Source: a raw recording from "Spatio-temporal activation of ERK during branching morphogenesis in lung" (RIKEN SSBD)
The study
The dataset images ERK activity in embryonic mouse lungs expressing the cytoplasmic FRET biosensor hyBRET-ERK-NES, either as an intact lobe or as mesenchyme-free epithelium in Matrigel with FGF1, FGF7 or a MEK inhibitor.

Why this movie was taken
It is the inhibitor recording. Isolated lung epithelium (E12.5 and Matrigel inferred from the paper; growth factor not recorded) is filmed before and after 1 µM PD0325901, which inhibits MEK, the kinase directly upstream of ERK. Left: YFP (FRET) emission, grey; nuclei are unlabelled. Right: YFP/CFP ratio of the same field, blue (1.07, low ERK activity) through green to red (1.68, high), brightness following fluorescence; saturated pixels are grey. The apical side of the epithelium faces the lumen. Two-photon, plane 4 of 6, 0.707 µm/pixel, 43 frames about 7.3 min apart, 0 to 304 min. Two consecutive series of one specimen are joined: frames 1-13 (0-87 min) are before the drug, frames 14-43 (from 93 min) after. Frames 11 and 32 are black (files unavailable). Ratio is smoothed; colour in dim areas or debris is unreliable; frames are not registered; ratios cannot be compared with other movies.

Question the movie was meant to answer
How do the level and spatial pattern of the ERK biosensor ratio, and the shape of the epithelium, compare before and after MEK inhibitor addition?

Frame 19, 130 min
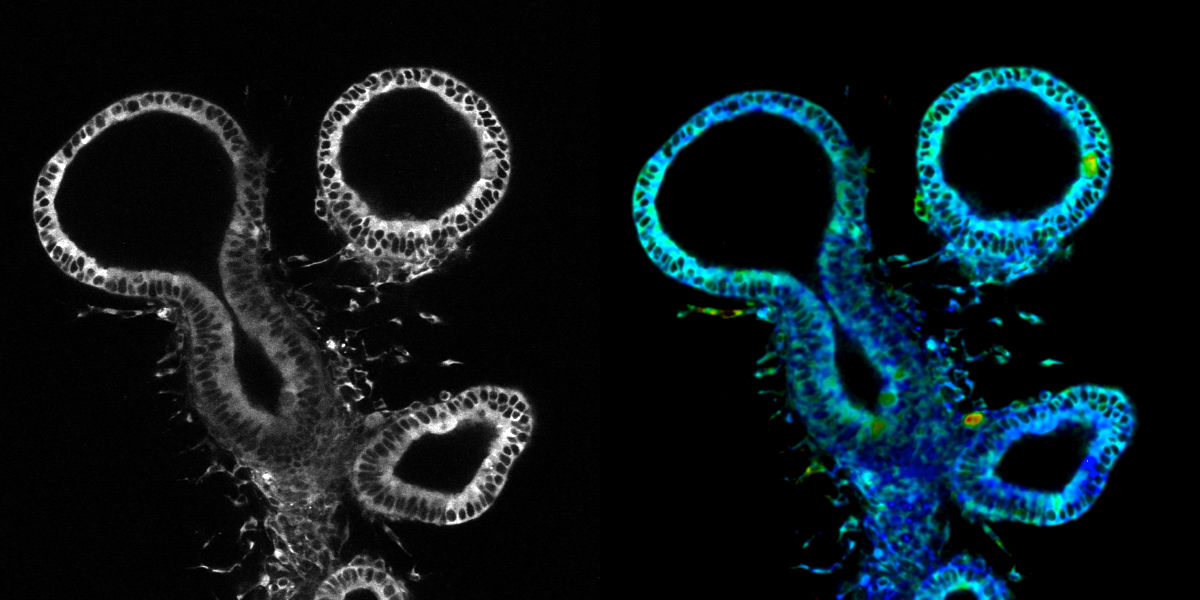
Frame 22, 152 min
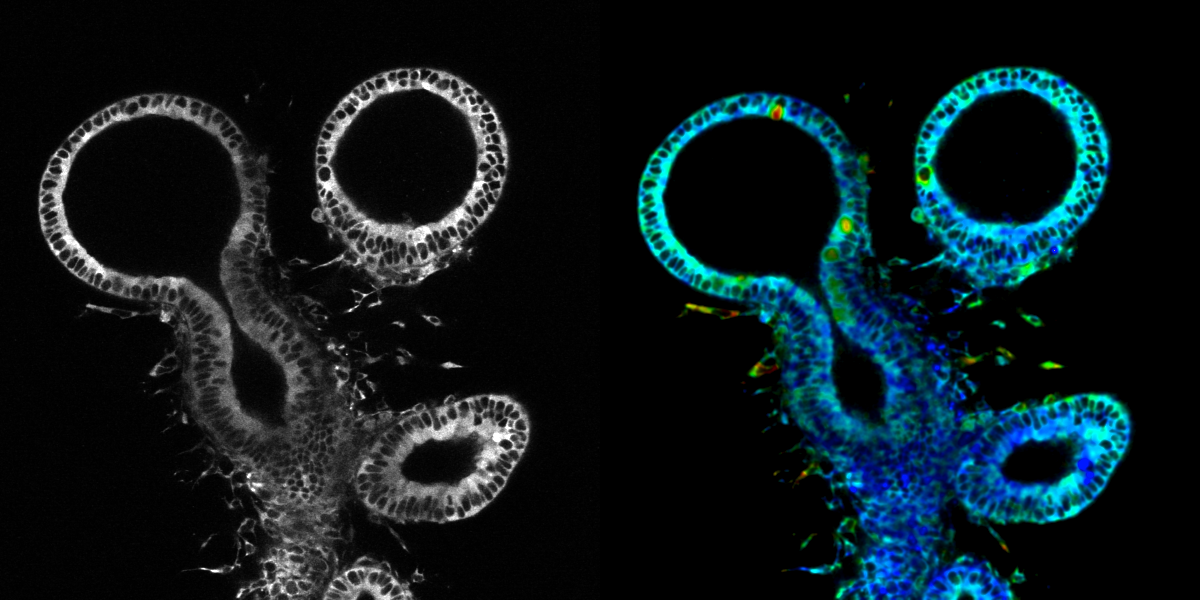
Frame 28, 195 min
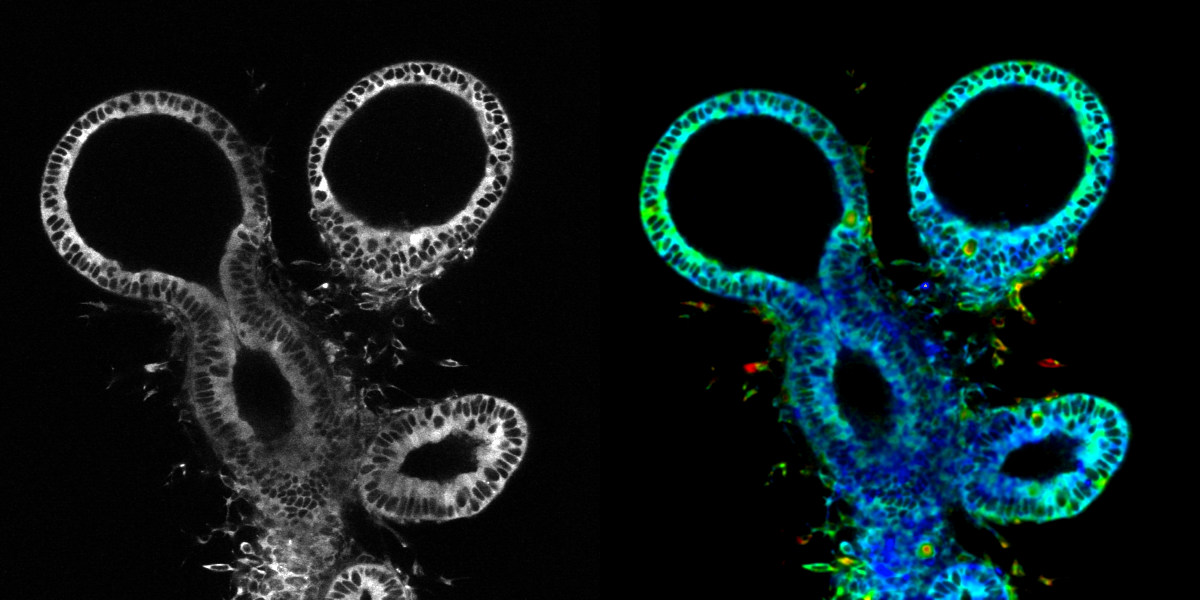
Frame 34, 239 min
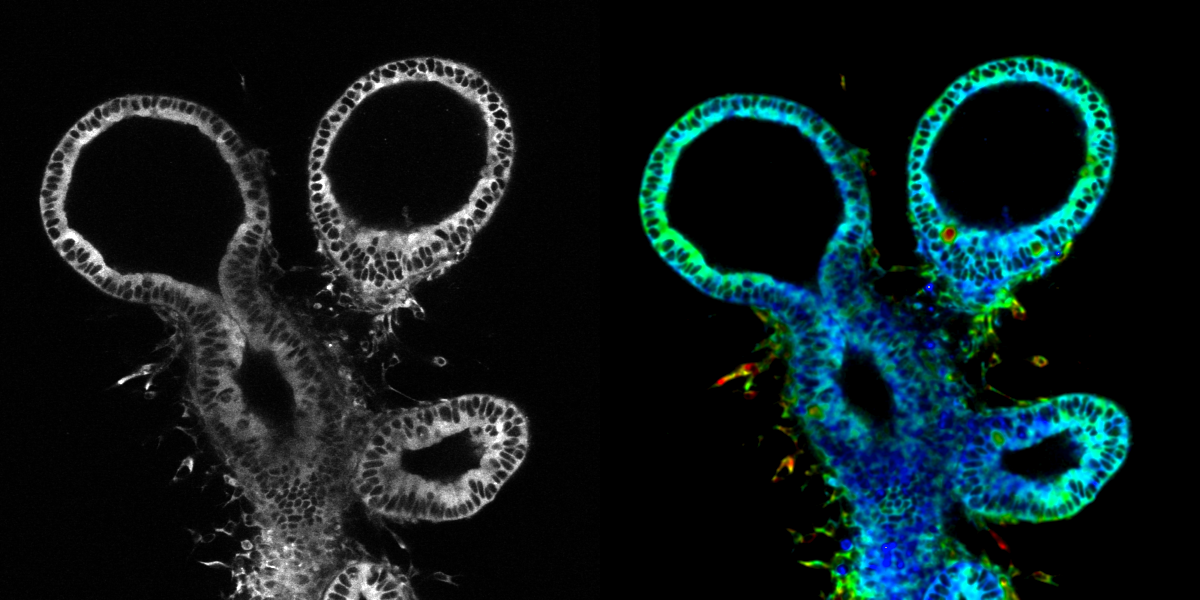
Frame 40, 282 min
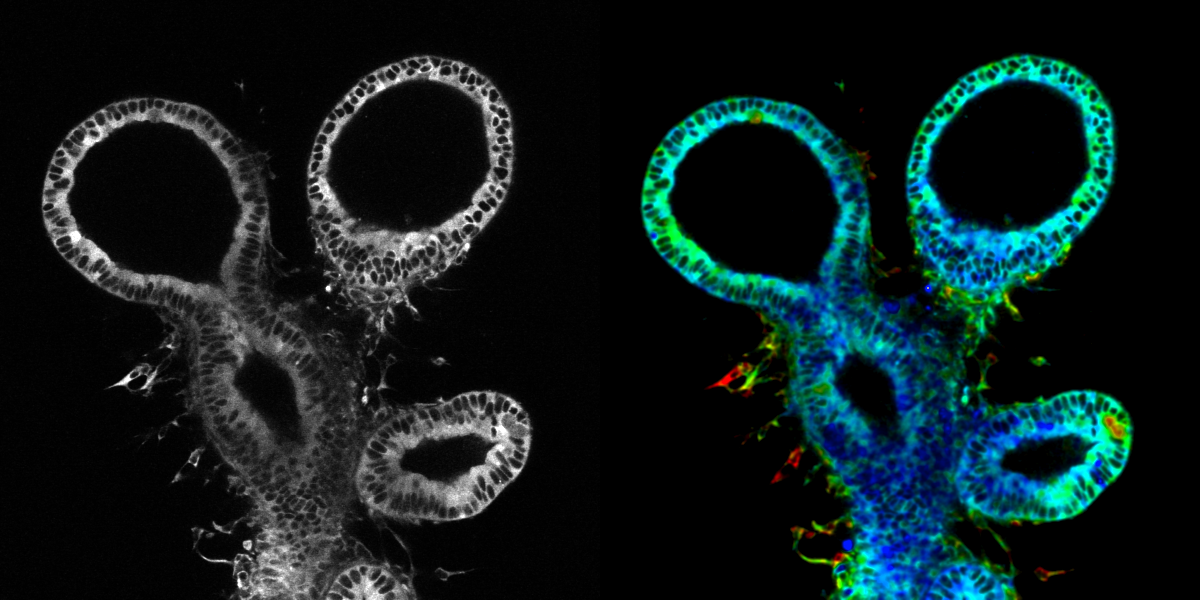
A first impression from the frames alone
ERK-sensor flashes that escape MEK inhibition and follow nuclear envelope breakdown. Under the drug, single cells reach a high ratio for about one to three frames. The clearest brighten around an intact nucleus, lose the nuclear hole at the peak, then fade (ring wall 152-174 min; a similar onset in the large bud at 297-304 min). Cdk1 is known to drive MEK-independent signal in related ERK reporters. Here the flashes may be an unintended live mitosis readout, and a contaminant of pulse counts in lung epithelium before the drug.

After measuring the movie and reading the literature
Dividing lung cells trip an ERK sensor
After a drug shuts down ERK signalling in embryonic lung tissue, the ERK sensor still lights up for about 15 minutes in cells that look like they are dividing, probably because a cell-division kinase also acts on the sensor, a flaw already known for this sensor family.

The cause of these flashes cannot be tested in this dataset: there is no DNA marker, CDK1 inhibitor or phospho-dead sensor, and the one other movie opened, an untreated lobe, showed no group effect (12 cells, p=0.37). What follows rests on one specimen and one plane.

The MEK inhibitor lowers the ERK sensor throughout the epithelium within about 20 minutes, from a median ratio of 1.37 to 1.18. Against that low field, single cells still flash. In the clearest case, in the ring wall, a cell swells around a large round nucleus, its cytoplasm warms while the nucleus is still dark, the nuclear hole vanishes and the rounded cell is red for two frames, and the flash ends. The onset in the large bud at the end of the movie is also genuine.

How general is it? Of 22 strong flashes, about 18 follow this course by eye, several ending with two small daughter-like nuclei. An automatic rule for hole loss, applied without looking, is met by 30 of 62 tracks (22 of 30 strong ones) against 18 of 192 random tissue points. So the link is strong but not universal: the rest include dim, unclear spots, and thin stromal cells or debris with sustained colour, which is a different phenomenon.

The first reader's order needs correcting. In twelve events with visible hole loss, the local excess is 0.03, 0.11, 0.33, 0.24 and 0.04 for frames -2 to +2. One frame before hole loss, 11 of 12 exceed the 95th percentile of control nuclei, and in 9 of 12 the nucleus is also still dark; two were already filling and one hardly rose. The signal therefore usually starts just before envelope loss. That, the absence of saturated pixels, and flat control nuclei argue against an optical or smoothing artefact without excluding one.

Starting instead from rounded cells in YFP, five of eight under drug were hot and three doubtful picks were not; ten before the drug were moderately raised as a group, though three were flat or low. Contamination of pre-drug ERK pulses is thus plausible here, not established.

The best explanation is mitosis, seen in cell shape, with off-target phosphorylation by Cdk1, inferred. The sensor is EKAREV carrying a luciferase (PMC5997707), and EKAR-type sensors are already reported to respond to CDK1 in G2/M (PMC12616953). Real ERK activity is reported to switch off before mitosis in zebrafish and fly embryos (PMC7615346). One counter-report exists: in mouse ES cells, sensor pulses disappeared under the same drug, although mitotic cells were not discussed in what I read (PMC10257726).

The source paper could not be read. What is left as new is a well-resolved lung instance of a published sensor flaw, useful mainly as a warning to users of this mouse line.

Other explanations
1. Real MEK-dependent ERK activation in mitosis despite the drug (0.04). Against: the field is flat and low, and ERK is reported switched off just before mitosis in zebrafish and fly embryos (PMC7615346). Not tested here. 
2. Optical or processing artefact of rounding or of sensor entering the nuclear space (0.08). Against: in 9 of 12 the rise starts with a dark nucleus, the ratio is back to baseline at +2 in events 3, 5 and 8 while fill is still 0.46-0.76, control nuclei do not rise (median change 0.003), and no pixel is saturated in the 12 flash cells. For: two events were already filling; no phospho-dead control. 
3. MEK-independent ERK activation or another mitotic kinase such as Plk1 or Aurora (0.05). Not separable. 
4. Dying cells (under 0.02): no fragmentation, and daughter-like nuclei follow in several. 
5. Thin stromal cells with sustained high ratio late in the movie are a separate, unexplained class.

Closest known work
Nearest: PMC12616953 (opened, passages). States that EKAR-type sensors are phosphorylated non-specifically by CDK1, giving non-ERK signal in G2/M, fixed in EKAREN4/5 by two substitutions (citing its ref. 17). Same: sensor family, cell-cycle phase, suspected kinase. Left as new: an instance in developing lung tissue, with hyBRET, under MEK inhibitor, with frame-level order relative to nuclear hole loss. 
PMC7615346 (opened, passages): ERK-KTR has MEK-independent Cdk1 off-target signal in zebrafish; says EKAREV was altered for the same reason, citing Ponsioen 2021 (not opened; not found). Differs: KTR, other embryos. 
PMC5997707 (opened, passages): hyBRET-ERK is EKAREV plus RLuc8, and so should share the flaw; passages read do not mention mitosis. 
PMC10257726 (opened, passages): nuclear EKAREV in mouse ES cells; pulses completely disappeared under 1 uM PD0325901. This is against a universal effect, though mitotic cells are not discussed in the passages read. 
PMC11364422 (opened, passages): EKAREV-NES lung epithelium, ERK against curvature; nothing on mitotic signal in passages read. 
PMC6387119 (opened, one passage): gives the EKAR substrate only.

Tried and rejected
An automatic YFP-only mitosis detector gave 2879 hits, mostly false, and found 13 of 17 known events, so its rates were not used. Pre-drug spot counts (4-10 per frame) are not read as mitoses, because ordinary ERK heterogeneity gives similar spots. Fig1H gave no group effect. Saturation rejected: 0% of pixels at 250 or above in all 12 timed flash cells. Temporal splicing cannot produce it: events recur from frame 16 to 43, long after the join at frame 14. The ratio is spatially smoothed and one plane is shown, so small excesses (0.03-0.1) and single-cell outlines are imprecise, and cells can leave the plane; 0.2-0.4 peaks in whole round cells with blue neighbours are beyond what smoothing gave at control nuclei.

